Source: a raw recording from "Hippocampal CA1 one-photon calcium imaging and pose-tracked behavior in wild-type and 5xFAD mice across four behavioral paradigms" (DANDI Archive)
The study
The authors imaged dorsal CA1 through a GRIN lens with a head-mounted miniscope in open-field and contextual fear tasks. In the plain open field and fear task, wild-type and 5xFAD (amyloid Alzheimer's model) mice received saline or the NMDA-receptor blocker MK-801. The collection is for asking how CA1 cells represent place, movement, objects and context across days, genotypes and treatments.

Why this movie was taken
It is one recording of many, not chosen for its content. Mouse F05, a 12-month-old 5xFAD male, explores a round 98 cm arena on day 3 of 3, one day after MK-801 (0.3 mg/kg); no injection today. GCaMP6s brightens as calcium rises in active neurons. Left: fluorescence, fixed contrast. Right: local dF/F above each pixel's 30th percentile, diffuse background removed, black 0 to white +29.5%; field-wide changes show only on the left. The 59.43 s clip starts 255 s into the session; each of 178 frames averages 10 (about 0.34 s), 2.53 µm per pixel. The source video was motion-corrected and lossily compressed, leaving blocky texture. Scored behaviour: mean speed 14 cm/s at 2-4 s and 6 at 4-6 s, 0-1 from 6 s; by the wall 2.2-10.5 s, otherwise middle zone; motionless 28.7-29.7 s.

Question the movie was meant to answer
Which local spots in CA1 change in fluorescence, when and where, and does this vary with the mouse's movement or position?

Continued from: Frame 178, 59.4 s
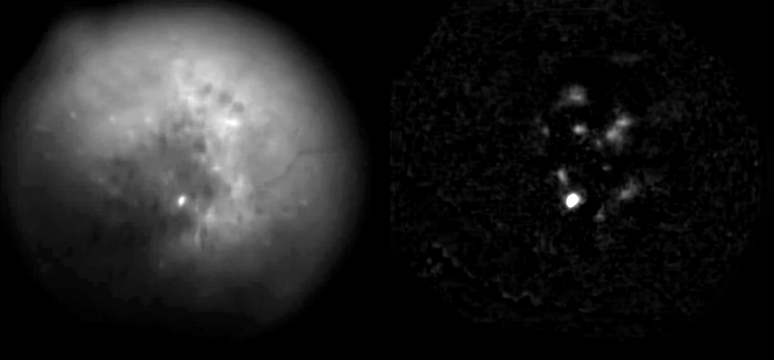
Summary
CA1 cells, probably mostly pyramidal neurons, fire in sparse, changing groups. Each burst lets calcium in, GCaMP6s brightens, and the signal fades over seconds as firing drops and calcium is cleared. During the run to the wall (2-4 s), activity passes from one neuron to another and then to several spots across the dark central region. As the mouse slows (4-6.4 s), recruitment continues in sequence, and most active cells then dim by 7.4 s. Whole-field fluorescence follows the same course, rising about 9% to a peak at 5.4 s and falling about 17% by 12 s. The lull is temporary. New or re-firing cells appear from 10.4 s and turnover continues to the end with the mouse nearly still, including intense flares at 22.2, 27.9-28.2, 37.6, 41-42 and 47.0-47.3 s. Some cells re-fire within seconds. Two sites about 175 µm apart brighten together at 47.0 and 51.4 s, then diverge. A new local group rises near 55 s and winds down, while one neuron bursts at 58.4 s and is still bright at 59.4 s. Shared input may recruit some cells, but their firing does not stay matched.

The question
The movie answers this partly. It shows clearly where and when signals change: soma-sized spots and larger patches, probably overlapping cells, mostly in and around the dark central region, turning over within seconds (compare 0.0, 7.4, 35.9, 51.7 and 59.4 s).

The link to behaviour stays unresolved. Recruitment during the run and slowing (2-6.4 s), then dimming at 7.4 s, would fit speed- or place-related drive, but there is only one run and one stop. The whole-field signal tracks running best. It also rises with speed in both wild-type clips compared, so this is not peculiar to this mouse, and it could be out-of-focus activity, blood flow or focus. Field-wide signal and the number of lit spots climb again at about 41-56 s without a run, when the scored speed is about 1 rather than 0 cm/s, so small head or body movements may matter. Recruitment from 10.4 s onward shows that running is not required, and turnover within the middle zone is not explained by zone alone. The motionless second (28.7-29.7 s) brings no volley or silence. Finer place or head-direction coding cannot be judged, nor can genotype or drug effects.

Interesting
1. The same sites are reused, including sites active around the run. One cell flares at 13.4, 27.9, 37.6 and 45.0 s within about 2 µm. The neuron bright at 0.0 s returns at 28.2 and 47.0 s, the neuron that flared on the run (2.7 s) returns at 48.3 s, and the pair that lit as the mouse slowed (5.4-6.0 s) returns at 41.3-42.0 s. This could mean ensemble reactivation or a few very excitable cells. I am fairly sure of the sites, less of cell identity. Extract single-cell traces across the session and compare recurrence with shuffled data and exact position.

2. Cells start together, then part. The pair at 47.0 and 51.4 s suggests shared input with cell-specific firing afterward. Confidence is low: there are only two coincidences, and at 51.4 s a close neighbour may supply part of the lower signal. Record CA1 field potentials alongside imaging and test alignment to ripples.

3. Activity is prolonged at rest. The site of the former doublet stays lit from about 48 s to the end, longer than one transient should last, with two close cells active in overlapping turns. It could reflect sustained firing, amyloid-related hyperexcitability or impaired calcium clearance. Prolonged signal is fairly certain; its cause is not. Wild-type clips from the same collection also hold sites lit for 18-30 s and recruit at a similar rate when slow or still (about 1.2-1.6 against 1.4 onsets per second here), so neither feature is evidence of disease. Compare event durations across many wild-type and 5xFAD sessions, using two-photon imaging with plaque labelling and electrophysiology.

